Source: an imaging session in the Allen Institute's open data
# Inhibitory neurons of visual cortex follow the pictures best when the mouse runs, even as it ignores them

This mouse could earn water by licking whenever a flashing picture changed. For most of an hour it ran instead, and at one point it went 27 minutes without a reward. When it sat still, it usually worked. Running and doing the task therefore came apart, which lets us ask which of the two the inhibitory neurons of primary visual cortex follow.

They follow running. While the mouse ran and let changes pass, nine in ten inhibitory cells were more active, two groups of them alternated in time with the pictures, and every kind of picture left a distinct pattern across the population. When the mouse sat still later in the hour, working or not, much of this faded. One signal held: the extra response to a changed picture began at about the same size whether the animal reported the change or ran past it.

## The circuit and the experiment

Inhibitory neurons, or interneurons, control when and where the excitatory cells of the cortex can fire. Other work divides them into a few families. Parvalbumin cells inhibit cell bodies, and somatostatin cells inhibit dendrites. VIP cells, common in the upper layers, mainly inhibit somatostatin cells and are inhibited in return. Layer 1, just under the surface, has its own interneurons, which sit among long-range inputs from the rest of the brain.

In this adult male mouse, interneurons of all families carried the calcium indicator jGCaMP8s, so any family name given to a cell below is a guess. Eight planes, each 400 µm wide and from 32 to 294 µm deep, were imaged about 11 times a second. They held 464 cells once likely duplicates between planes were removed. Activity is given as a percentage of each cell's average fluorescence, corrected for the glow of the surrounding fibres, called neuropil. Responses began roughly 50 ms after a picture appeared.

The mouse, head-fixed on a wheel, was still in training. One of eight natural pictures appeared for 250 ms, followed by 500 ms of grey, and repeated until another replaced it. There were 4,797 flashes and 294 changes, and no flash was ever left out. The pupil was not available, so statements about arousal are inferences.

## Running recruits the interneurons, and working does not

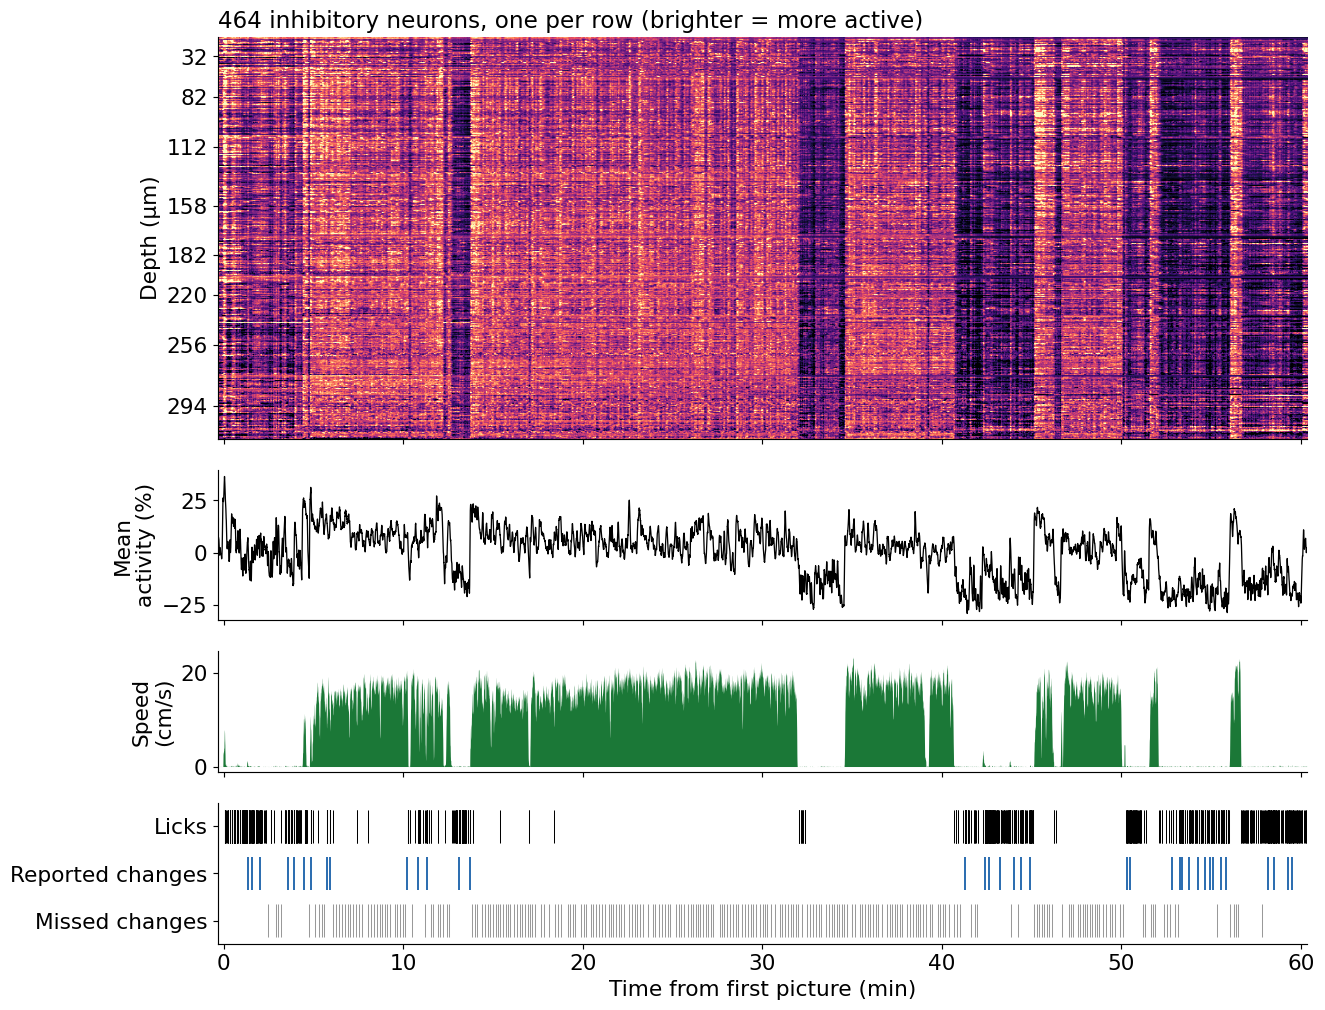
The mouse ran for 61% of the session, typically at 17 cm/s. It reported only 7 of the 217 changes that came while it was running. When still it reported 30 of 70, or 43%, against a 14% chance of licking after an unchanged picture. It understood the task, imperfectly, and rarely did it on the move.

The figure shows the whole imaged depth switching with the wheel. Running significantly raised the activity of 427 cells (92%) and lowered it in 8, after allowing for slow drift and the picture on the screen. The median rise was 18%. Population activity rose at all seven clean starts and fell at all eight clean stops. After a stop it took 3 to 5 seconds to fall halfway. That lag and the nearly uniform sign argue against movement of the tissue, and a 15% rise remained when the neuropil was subtracted in full.

Working had no comparable effect. In still periods with frequent licking, the median cell was within about 2% of its level in still periods with hardly any, though these totalled under three minutes, mostly in one stretch. Individual licks did leave a mark. Around 150 unrewarded bouts of licking, the population rose briefly by about 5%, starting some 0.3 seconds before the tongue touched the spout.

Running is known to recruit VIP, somatostatin and parvalbumin cells alike during visual stimulation (Pakan and colleagues, eLife, 2016), probably through neuromodulators such as acetylcholine and stronger excitatory input. In this session, working at the task did not substitute for it. The brief rise before licks may be a small dose of the same movement-related drive.

## Two groups take turns, until the mouse sits down

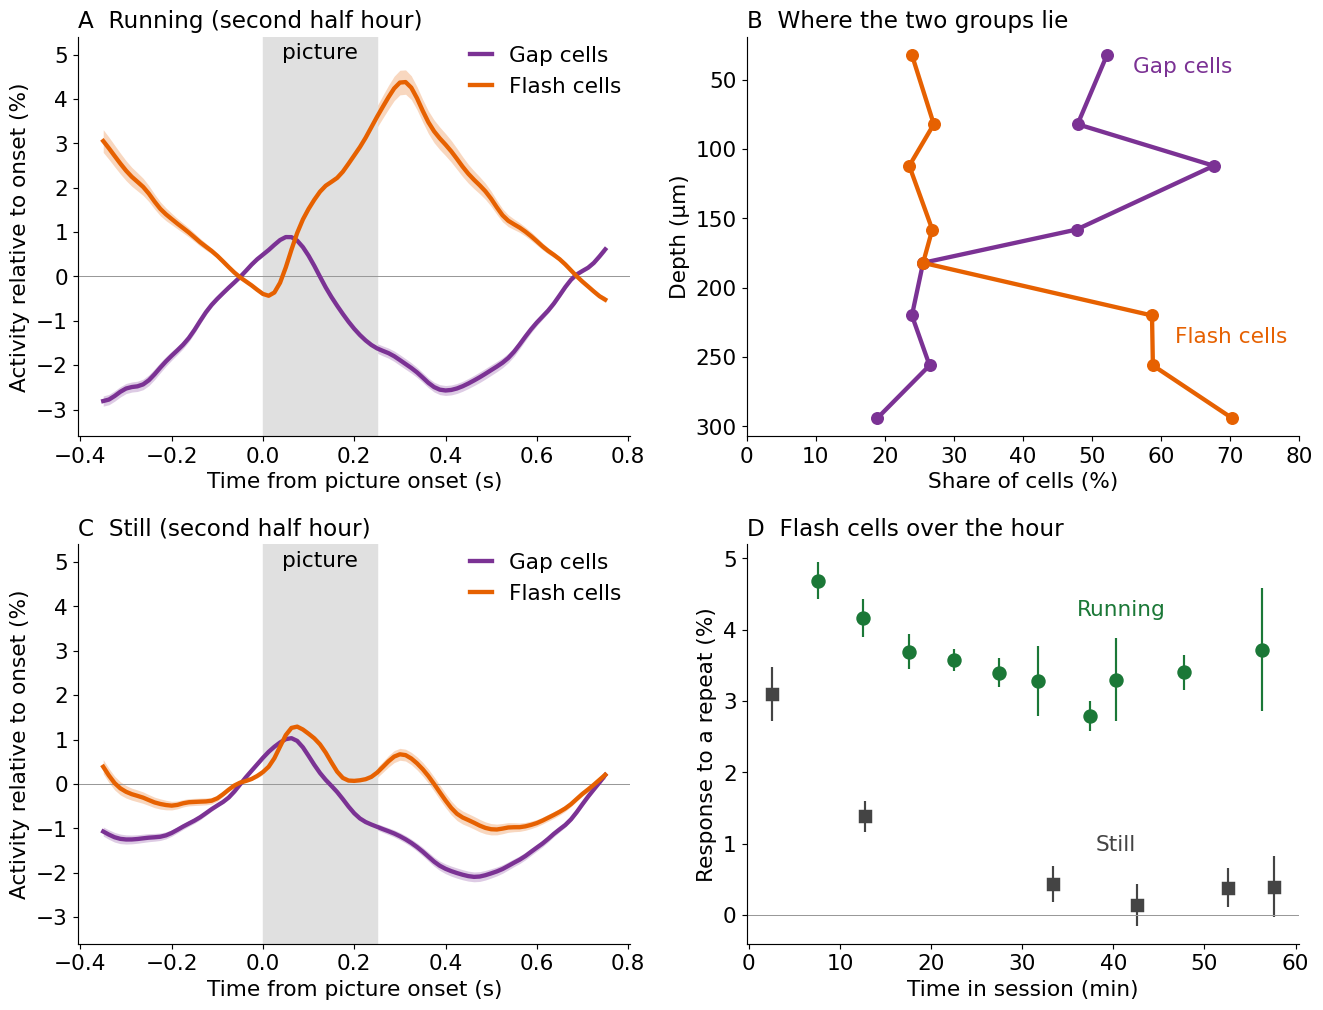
During running, most cells leaned one of two ways (panel A). The 189 "flash cells" were driven by repeated pictures. They rose by an average of 3.6% and peaked about 0.3 seconds after onset. The 180 "gap cells" did the reverse. They climbed by 2.7% during the last 0.3 seconds of grey, peaked about 50 ms after the picture arrived, and were then pushed down. Eleven cells did both and 84 did neither.

The groups lay at different depths (panel B). In the three planes down to 112 µm, 57% of cells were gap cells and 25% were flash cells. At 220 µm and below, the shares were 23% and 63%. Inhibitory activity thus rocks between upper and deeper cells every three quarters of a second.

The groups are two sides of a continuum, but a cell's place on it was stable: only two cells swapped groups between independent halves of the data. The neuropil almost never showed the gap pattern, and 72% of gap cells kept their label with no neuropil correction at all. The groups also differed in a property not used to define them. Running raised the median gap cell by 27% and the median flash cell by 12%.

In this task, identified VIP cells ramp up between familiar pictures and are suppressed by their onset (Garrett and colleagues, eLife, 2020). VIP and somatostatin cells also prefer weak and strong contrast, respectively (Millman and colleagues, eLife, 2020). Many gap cells are therefore probably VIP cells, and many flash cells the somatostatin and parvalbumin cells that pictures recruit. Gap cells also made up half of the top plane, so layer 1 types probably share the pattern. The ramp looks like anticipation, but recovery from inhibition would look the same with a fixed rhythm.

The alternation depended on the animal's state (panel C). In the second half hour, flash cells answered a repeated picture with 3.1% during running and only 0.4% during stillness, or 0.7% if flashes near licks are included. The response was smaller in 96% of flash cells picked from the first half hour. What remained was a blip at picture onset and another at offset. The gap cells' ramp shrank less, from 2.7% to 1.2%. The two groups no longer opposed each other: the average correlation between a gap cell's cycle and a flash cell's cycle went from −0.40 to +0.44. The loss of opposition survived stronger neuropil correction, although much of the positive correlation did not.

Neither work nor stillness alone can be the explanation. Flash cells were just as weak, at 0.5%, through a two-minute rest without a single lick. Yet during the first five minutes, when the mouse was both still and working, they responded with a healthy 3.2% (panel D). Over the hour the response in the still animal fell by more than four fifths, while the response in the running animal fell by about a third, from 4.6% to 3.1%. Fading of the indicator cannot account for the difference, because the response came back whenever the mouse ran.

Locomotion is known to shift visual cortical neurons from transient to sustained responses (Horrocks and colleagues, Nature Communications, 2024), which matches the shapes seen here. My guess is that the sustained response needs arousal. The start of the session supplied it even to a sitting mouse, and later only running did. Habituation to the pictures, partly overridden by running, would fit too.

## The cortex registers changes that the mouse ignores

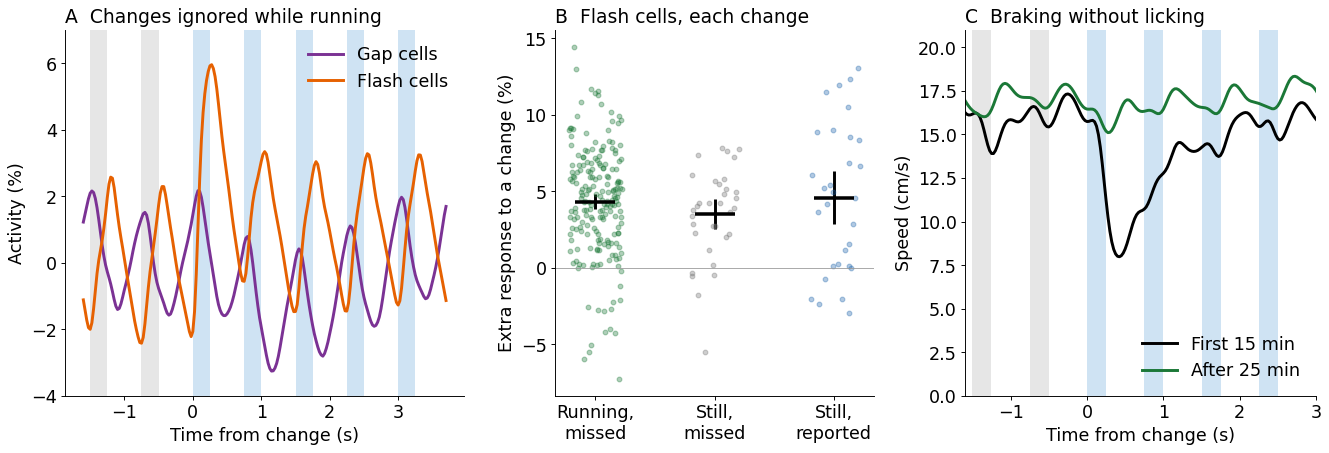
There were 201 changes during running with no lick anywhere near them. Flash cells responded to these with 7.3%, against 3.0% for the preceding repeat, measured about 0.1 to 0.3 seconds after onset (panel A, where blue bars mark the new picture). By the second showing the response was already back to 2.8%. All eight pictures produced the boost. Across the whole population, 144 cells responded significantly more to a change and almost none responded less. From a single flash, the population told a change from a repeat with 85% accuracy on held-out trials, where chance is 50%.

This early extra response depended little on what the mouse did (panel B, with 95% confidence bars). It was 4.3 ± 0.3% for changes ignored while running, 3.5 ± 0.5% for 34 changes missed while still, and 4.6 ± 0.9% for 30 changes reported while still (mean and standard error). In the still mouse it halved over the hour, but ended no smaller than during running. Stillness thus removed most of the response to repeats and spared the increment for a change.

Reported changes pulled ahead as the lick approached. From 0.3 to 0.5 seconds, the extra response in the still mouse was 8.7% for reported changes and 3.9% for missed ones. Mistaken licks at repeats added 5%, about the size of this difference, so it probably belongs to the action.

The legs show that some ignored changes were noticed (panel C). In the first quarter hour, the running mouse braked by 6.2 cm/s after a change without going on to lick. After 25 minutes it braked by only 0.9 cm/s. Over the same period the flash cells' extra response fell much less, from 5.8% to 3.8%. Braking did not produce the neural signal, which was still 4.4% on the 83 changes with little or no slowing.

Gap cells took a different course. After a small initial increase, they dipped by an average of 1.4% over the next two flashes when the running mouse ignored a change. They rose by 3.8% after reported changes, when licking and water were added.

The simplest mechanism for the boost is adaptation specific to the picture: one showing weakens the inputs that carry it, and a new picture arrives through fresh ones. The later dip in gap cells could be inhibition from the flash cells, although larger boosts brought no deeper dips. Since the signal was present on ignored trials, the failure to respond probably arose beyond this circuit, in the decision to act.

## Each picture sets a level, and activity surges when the pictures end

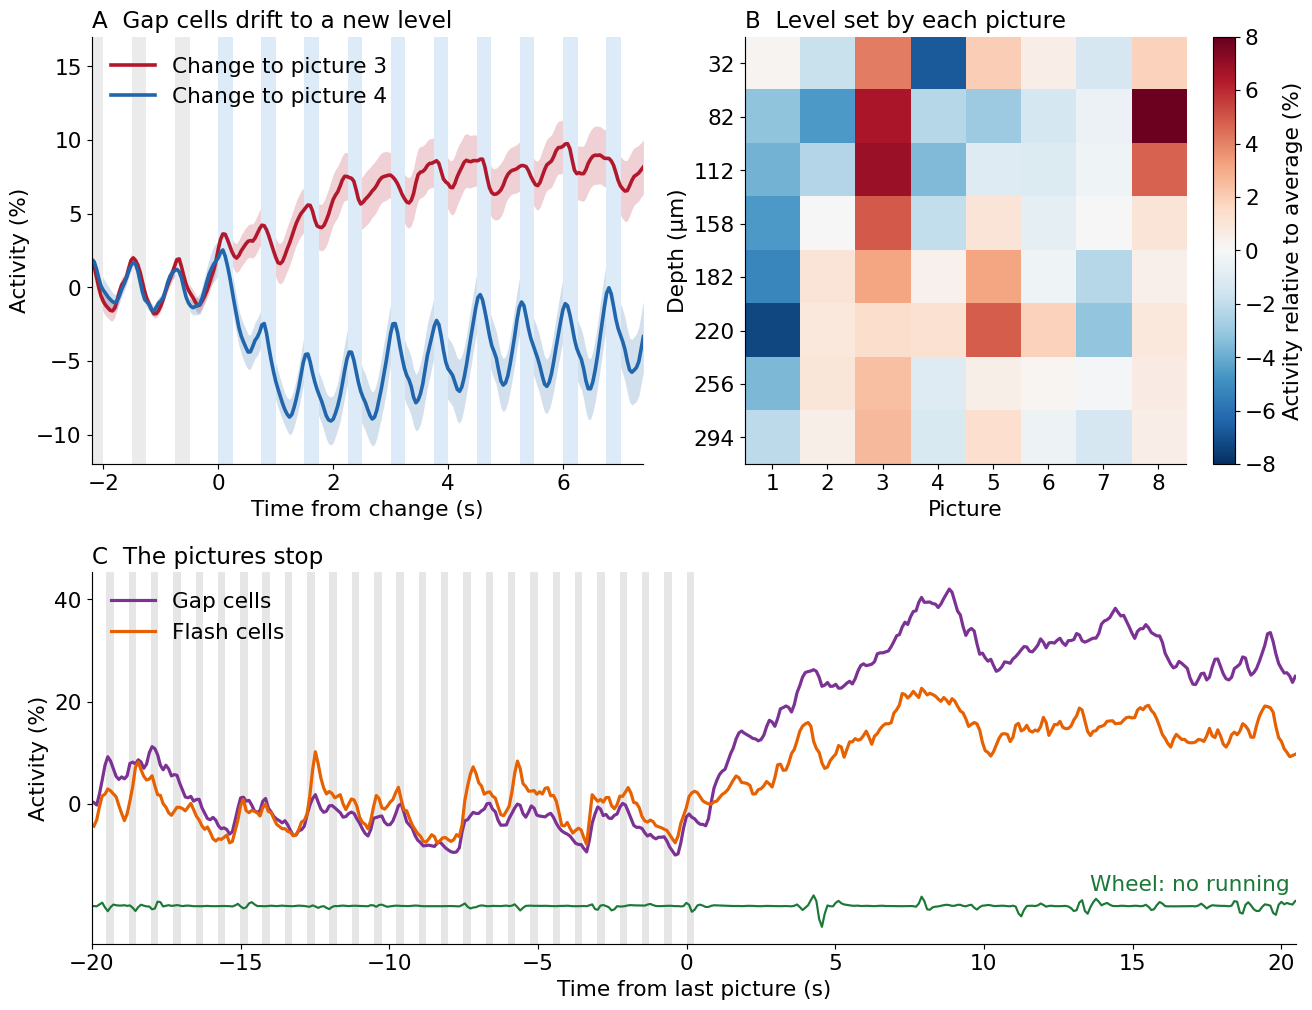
The rocking with each flash rides on something larger and slower. During steady running, the average activity of 456 of the 464 cells depended on which picture was being repeated. The median cell differed by 17% between its highest and lowest picture, several times the size of its flash-by-flash swing. Running speed was the same for all eight pictures, to within about 0.5 cm/s.

Gap cells took part fully, even though pictures suppress them. After a change they drifted to a new level over several flashes (panel A), getting halfway in 1.4 seconds and nine tenths of the way in about 4 seconds. Flash cells took about 0.7 and 2.5 seconds. Gap cells also tended to agree with one another: 80 of the 180 were most active with the same picture, number 3 in the figure.

Different pictures lowered different depths (panel B). Picture 4 held the top plane about 7% below its average and left cells at 220 µm almost untouched. Picture 1 did the opposite, lowering cells at 220 µm by 7% and sparing the top plane. Only the first lowering kept its size in stillness. A scene therefore helps to set where in the cortical depth inhibitory cells are active.

These levels lasted through the grey. A single moment, 0.3 to 0.4 seconds after the picture vanished, identified it with 99% accuracy during running, even when the pattern was learned from the other half of the running time. Chance is 12.5%. Gap cells alone reached 97%. With matched amounts of data from later in the session, accuracy was 96% during running and 72% during stillness. This need not be a memory held in firing, because calcium outlasts spikes and accumulates over repeats. The likely source of the levels is the contrast and texture that each picture places on this patch of the visual field, though picture-dependent pupil size could contribute.

When the flashes stopped at the end of the session, the mouse stayed still, yet activity rose in 411 cells (panel C). Gap cells led, gaining 17% within the first three seconds against 5% for flash cells. From 4 to 20 seconds they stood 31% and 15% above their earlier levels. The population as a whole rose by 23%, close to its level during running. No other stretch of stillness produced a rise of more than 11%.

The early lead of the gap cells resembles the ramp that VIP cells show when an expected picture is omitted (Garrett and colleagues, 2020). Release from suppression is unlikely to be the whole story, however. Flash cells rose too, and in 15 still seconds before the first picture, gap cells stood only about 4% higher than in the still minutes that followed. My guess is that the unexpected ending aroused the mouse. This happened once, and what the screen showed afterwards is not documented.

## What the cells share, and which ones keep quiet

With the effects of picture, speed and drift removed, interneurons still rose and fell together. The average correlation between two cells, from one flash cycle to the next, was 0.16 during running and 0.28 during stillness, against zero for time-shifted traces. Full neuropil subtraction lowered these to 0.11 and 0.20. Even in steady running, one common fluctuation accounted for 23% of the remaining variance. It lost half its correlation with itself in about three seconds and was almost unrelated to speed. Gap and flash cells, opponents within each cycle, were partners on this slower scale, with a correlation of +0.14.

At the core of this fluctuation, with no sharp boundary, lay 78 cells, of which 74 were no deeper than 158 µm and 55 were gap cells. Identified in the first half of the running time, they had an average correlation of 0.47 in the second half, against 0.13 among the other cells. Neither brightness nor neuropil explained this. Distance mattered little: the correlation was 0.51 for cells within 75 µm of each other across the cortical surface, and 0.43 for cells more than 250 µm apart. They were not a separate network, since their average tracked that of all other cells with a correlation of 0.85.

Such wide, even coupling suggests a broadcast input, perhaps a neuromodulator to which some cell types are especially sensitive. Interneurons of the same molecular type are known to fluctuate together and to differ from other types in how they follow brain state (Bugeon and colleagues, Nature, 2022). If that is the cause here, even a steadily running mouse passes through changes of internal state that the wheel does not reveal.

Finally, most of these interneurons were anything but sparse. They varied continuously around a standing level, and the typical flash cell gave at least half its best response to four of the eight pictures. Only 27 cells had traces dominated by occasional large events. They included 10 of the 46 cells in the top plane, in layer 1, but only 2 of the 188 at 220 µm and below. The contrast held when only bright cells were compared. The ten layer 1 cells typically produced a few dozen large events in the hour, each lasting about five seconds at half height. Two thirds of the largest came in the quarter of the time when deeper cells were most active. These layer 1 cells may have a high threshold for a drive that the others follow continuously.

## What this hour suggests

In this mouse, inhibitory activity was set on three time scales. Running moved nearly all cells up for minutes. The current picture tilted activity between depths for seconds. During running, each flash then shifted activity from upper gap cells to deeper flash cells in a fraction of a second. A change of picture added a brief signal on top, whether or not the animal used it.

This is one session in one animal, with no excitatory cells recorded, so the effect of all this activity on the cortex's output remains unmeasured. It does show that strong, well-ordered sensory activity in interneurons is no evidence that an animal is doing its task. Here it was strongest while the mouse was doing something else.

